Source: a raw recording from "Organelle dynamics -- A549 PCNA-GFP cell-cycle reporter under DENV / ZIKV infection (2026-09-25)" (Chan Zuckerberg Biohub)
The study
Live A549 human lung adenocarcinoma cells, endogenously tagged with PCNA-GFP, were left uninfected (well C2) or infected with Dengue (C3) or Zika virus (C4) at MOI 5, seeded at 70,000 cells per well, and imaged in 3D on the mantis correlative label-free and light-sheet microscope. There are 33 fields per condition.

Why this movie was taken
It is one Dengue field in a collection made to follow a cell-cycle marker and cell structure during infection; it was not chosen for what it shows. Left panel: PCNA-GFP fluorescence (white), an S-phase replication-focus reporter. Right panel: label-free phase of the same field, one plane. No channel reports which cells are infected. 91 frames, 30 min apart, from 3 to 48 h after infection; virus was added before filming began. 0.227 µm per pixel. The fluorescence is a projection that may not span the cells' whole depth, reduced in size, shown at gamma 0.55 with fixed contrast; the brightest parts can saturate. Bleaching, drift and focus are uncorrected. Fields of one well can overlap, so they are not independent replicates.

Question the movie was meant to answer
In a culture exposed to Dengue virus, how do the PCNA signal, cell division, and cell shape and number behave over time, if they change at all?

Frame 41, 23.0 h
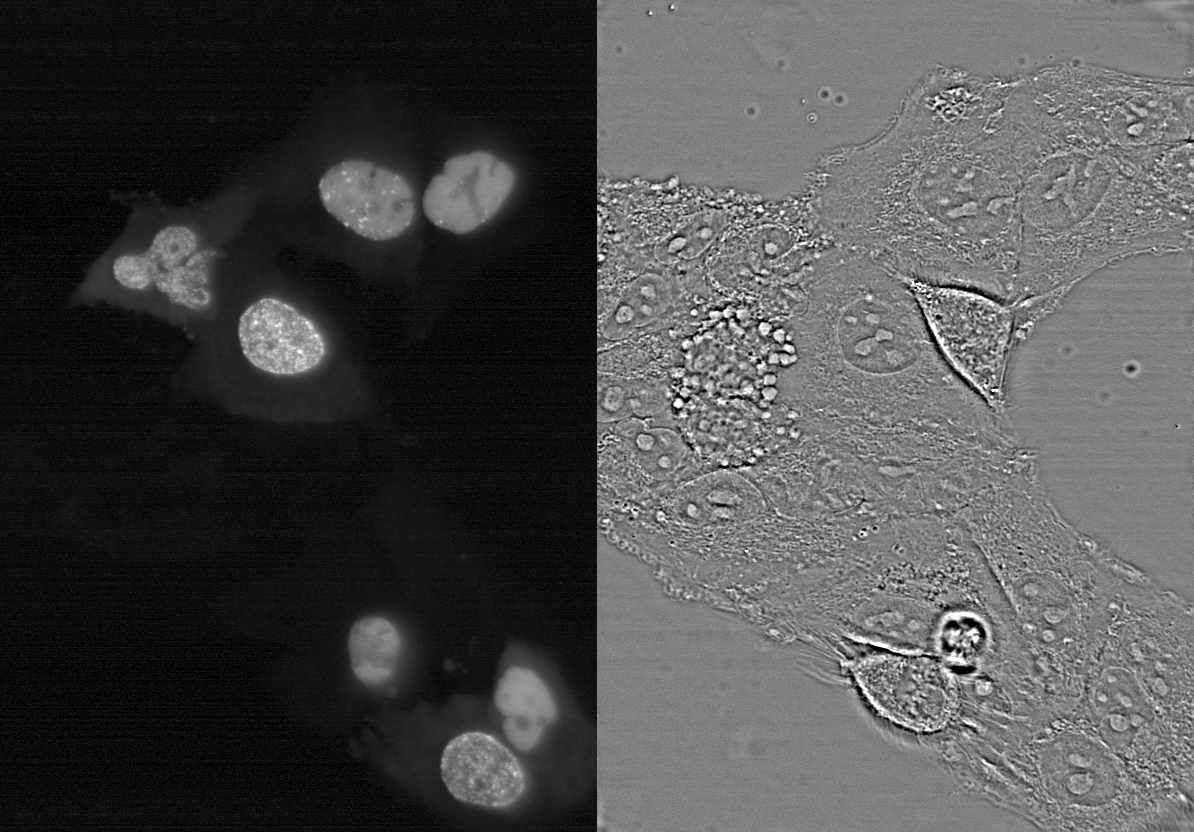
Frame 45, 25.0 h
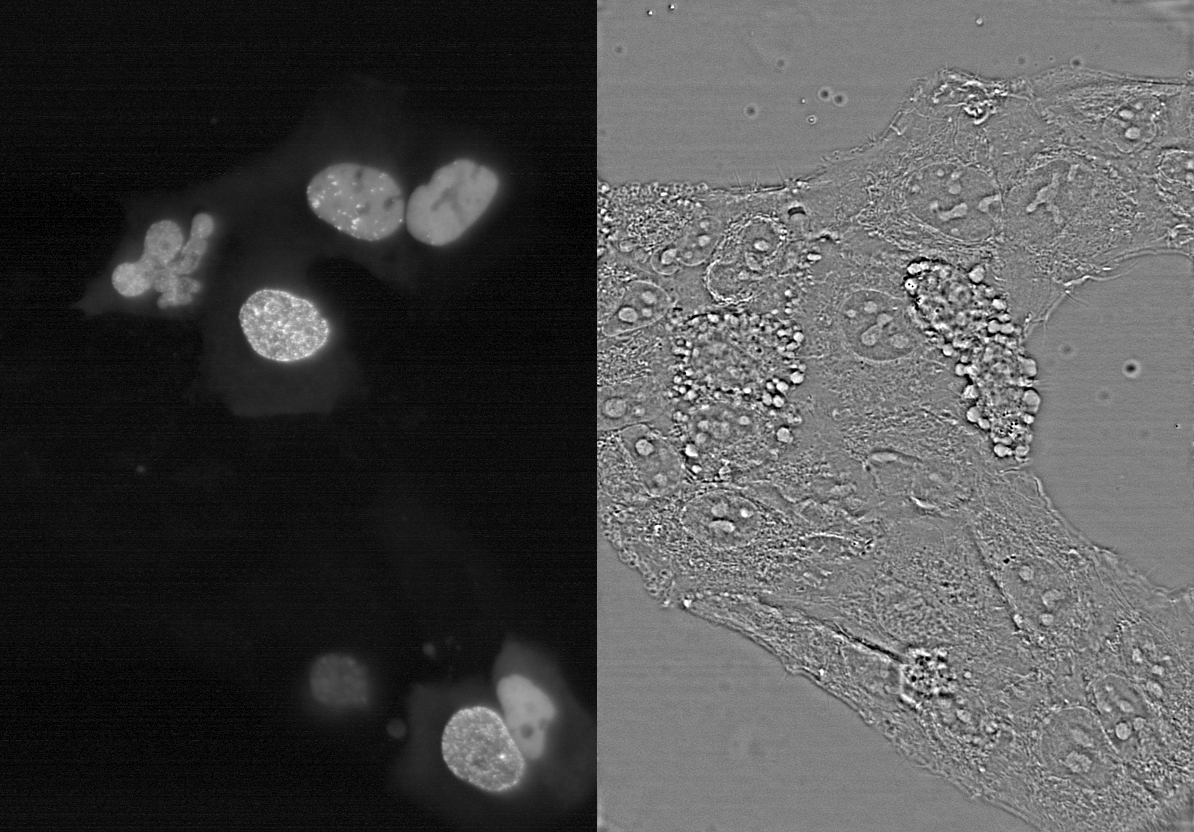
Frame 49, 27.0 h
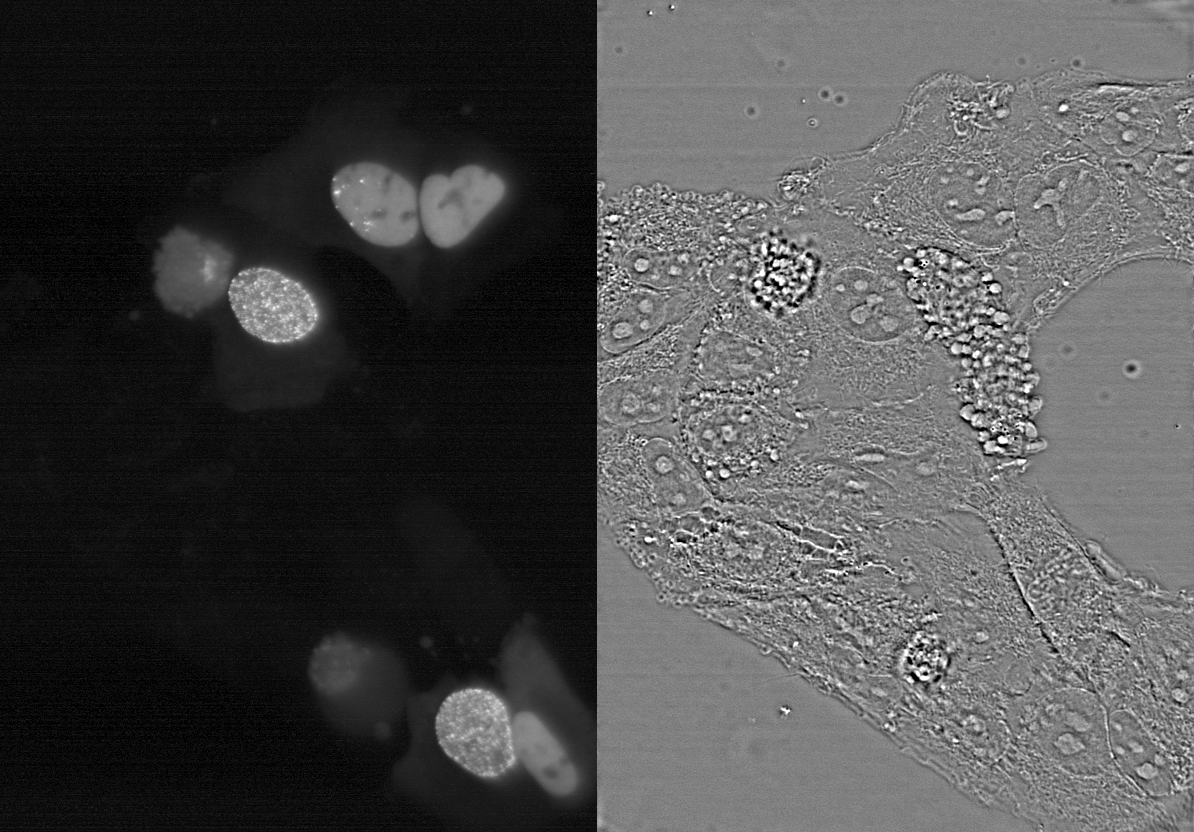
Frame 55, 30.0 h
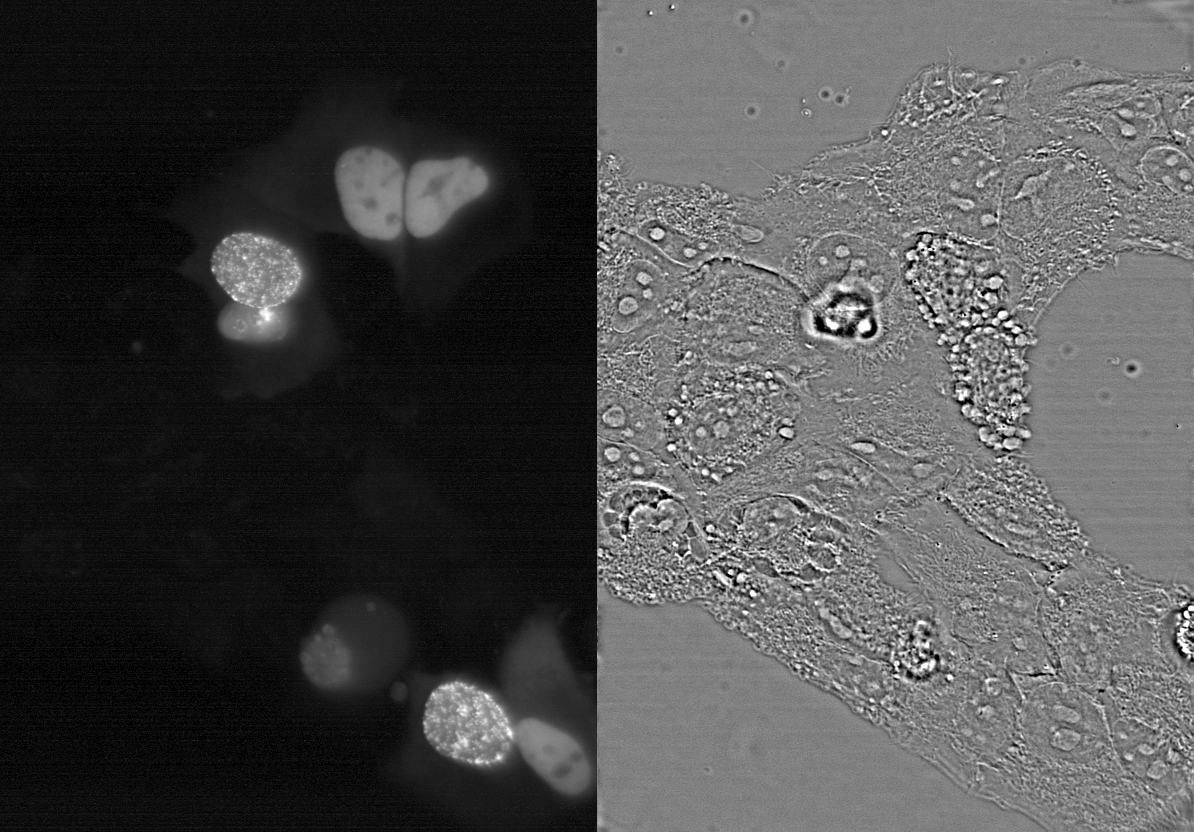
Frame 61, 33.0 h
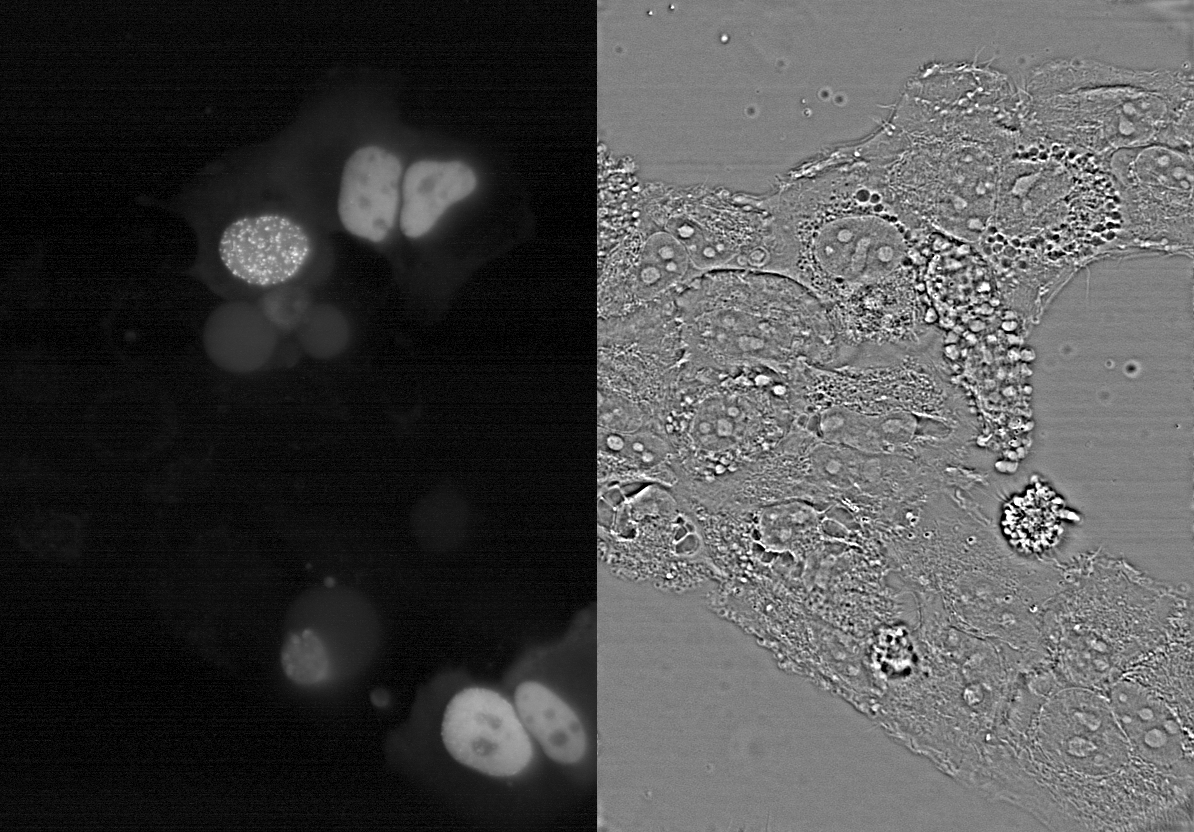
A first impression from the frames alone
Tagged cells that finish S phase after about 22 h do not divide, whereas those that finished before 10 h divided within about 1 to 2 h. Seen: the central and lower cells go from late-S foci through even PCNA to mitosis by 8.0 and 11.0 h. Four later nuclei release their foci at about 22.5, 27.5, 30.5 and 36.5 h, then stay even until collapse or the end of filming; the right upper one stays even for about 25.5 h. Inference: the G2-to-M step fails once exposure passes a certain time, while late-S clamp unloading still works. Checkpoint arrest, mitotic bypass into a G1-like state, or unfinished replication below focus detection all fit. Infection is unmarked and there are only four cells.

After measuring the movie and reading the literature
Late dengue-exposed cells lose replication spots, never divide
In one dengue-exposed well, none of 11 labelled cells that lost their DNA-copying spots after about 19 hours went on to divide, while all 8 comparable uninfected cells did; why is untested.

Untested first: infection in these cells, DNA content and checkpoint state. There is one well per condition, and raw z-stacks were not available.

A cell copying its DNA shows PCNA as fine foci that become large, sparse late-S foci, then vanish at the S/G2 transition; mitosis follows within hours (established knowledge). The first reader saw early cells in this Dengue field obey this and late ones not.

That is in the pixels. Two cells lose foci at 6.0 and 9.5 h and round up 2 and 1.5 h later. Four later nuclei lose foci between 22 and 36.5 h and never divide, the longest staying even for 25.5 h.

It repeats. In field 0336 a cell leaving S at 11.5 h divides, four leaving at 22.5-23.5 h do not; in 0018 three leaving at about 19-30 h do not. The first reader's refutation test was run: in two uninfected fields all eight scored late exits (24-42.5 h) divide, roughly 2-4 h later. Late exits divide 0/11 versus 8/8. These are clustered cells, some of them sisters.

'Finished S phase' is doubtful for most. All 12 control exits scored show a coarse late-S pattern beforehand (bright fraction 0.20-0.28), as do three early Dengue dividers. Nine of 11 Dengue non-dividers do not (0.03-0.13); the two upper main-movie cells do (0.24-0.26) and still fail to divide. So a G2-to-M failure is clear in two, and an abnormal end of S is possible in nine.

Evidence against an early end matters. S occupancy is short in 0018 (5.5-8.5 h against 12.5-16.5 h in control), but 11-12.5 h in 0336, 15.5 and 21 h in the main movie. Nuclei grow in S about as in controls. Two other texture measures overlap between groups. Slow but complete replication remains possible. The projection could weaken foci, but both patterns occur in one movie with sharp nucleoli, and it could not hide mitosis.

Untagged neighbours still divide late, so the block is not culture-wide. Viral or innate translation shutdown, replication stress and p21-driven exit all fit; PCNA alone cannot separate G2 arrest from bypass. The Zika field adds one divider and one non-divider.

No paper accompanies the record. The nearest paper opened, on Zika in neural progenitors, reports forced mitotic entry, the reverse (PMC9093132). Viral S or G2 arrest is known elsewhere (PMC3887112, PMC3899331, PMC9937006; abstracts only). New here is the per-cell timing and the missing late-S pattern. EdU, DNA content, cyclins, p21 and viral antigen in tracked nuclei would decide.

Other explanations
Probabilities overlap where stated.
1. Complete S then G2 checkpoint arrest: fits 2/11 clearly; possible in the nine if late S looks different under exposure. About 30% as the general account.
2. G2 slippage/bypass to a G1-like state: not separable from arrest by PCNA; no second S phase identified. About 20%, as a later fate that overlaps the others.
3. General sickness or translation shutdown (viral or innate) rather than a specific cell-cycle action: about 40%, overlapping. Many of these cells collapse hours later; others stay intact for more than 20 h.
4. Phototoxicity, medium or crowding: about 7%; uninfected cells filmed the same way divide to about 46 h. A well effect unrelated to virus cannot be excluded with one well per condition.
5. Imaging artefact for the missing late foci: about 10%. The projection may not span the nucleus, is reduced and gamma-clipped; raw z-stacks were not available to check. Against: nucleoli stay sharp, saturation in the nine is <=1%, and two nuclei in the same movie show coarse foci at 22 h. It could not produce the lack of division, which is also judged from rounding and daughters.

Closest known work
Nearest paper opened: PMC9093132 (passages only). Zika in human neural progenitors causes DNA damage without Chk1/Chk2 activation and unscheduled mitotic entry. Same: a flavivirus disturbs cell-cycle control. Differs: opposite direction, other virus and cell type.
Not opened, abstracts only: PMC3887112, parvovirus depletes cyclin B1 and prevents mitotic entry; same outcome, DNA virus. PMC3899331, time-lapse of HIV Vpr G2 arrest and apoptosis. PMC9937006, coronavirus polymerase binds host DNA polymerase delta subunit, with S-phase arrest. PMC10653888, dengue/Zika eIF2alpha phosphorylation peaks at 24 h, DENV4 arrests translation; a possible cause, no cell-cycle measurement in the abstract. PMC12316910, G2 DNA damage causes mitotic bypass. PMC5464964, endogenous PCNA reporter method.
Left as new, as far as these searches reach: the per-cell timing under dengue exposure, and focus loss without the late-S pattern. Searches 24-26, 31-33, 35, 38, 39 cover open-access titles and abstracts only.

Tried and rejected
A fixed threshold near 22 h: the 0018 exit at 19 h already fails, so in these fields the change is only bracketed between 11.5 h (last tagged Dengue exit that divided) and 19 h. A whole-culture mitotic block: rejected, untagged cells still round and divide late. Premature shutdown in all four main-movie cells: rejected, two show late-S foci.
Measurements against or weaker than my reading: peak texture does not cleanly separate the groups (early Dengue dividers 0.22, non-dividing lower nucleus 0.21); the 98th-percentile ratio overlaps (1.69 in a 23%-saturated divider and 1.94 in a control, against 1.5-2.1 in the nine). Only the bright-fraction measure separates them, and it was one of four tried, with a threshold chosen without pre-registration. S durations and nuclear growth in several of the nine look near normal.
Not counted: the lobed sister in the main movie (foci fade about 20.5 h, dies about 26 h, no division), debris, and tracks overlapped by dead cells. One counted 0336 nucleus is cut by the frame edge; another has texture raised at 25-30 h by a dead cell lying over it. Scoring was by eye and unblinded.
Disclosure: an unopened folder (other8) on disk was included in one bulk computation, then dropped and used for no claim.

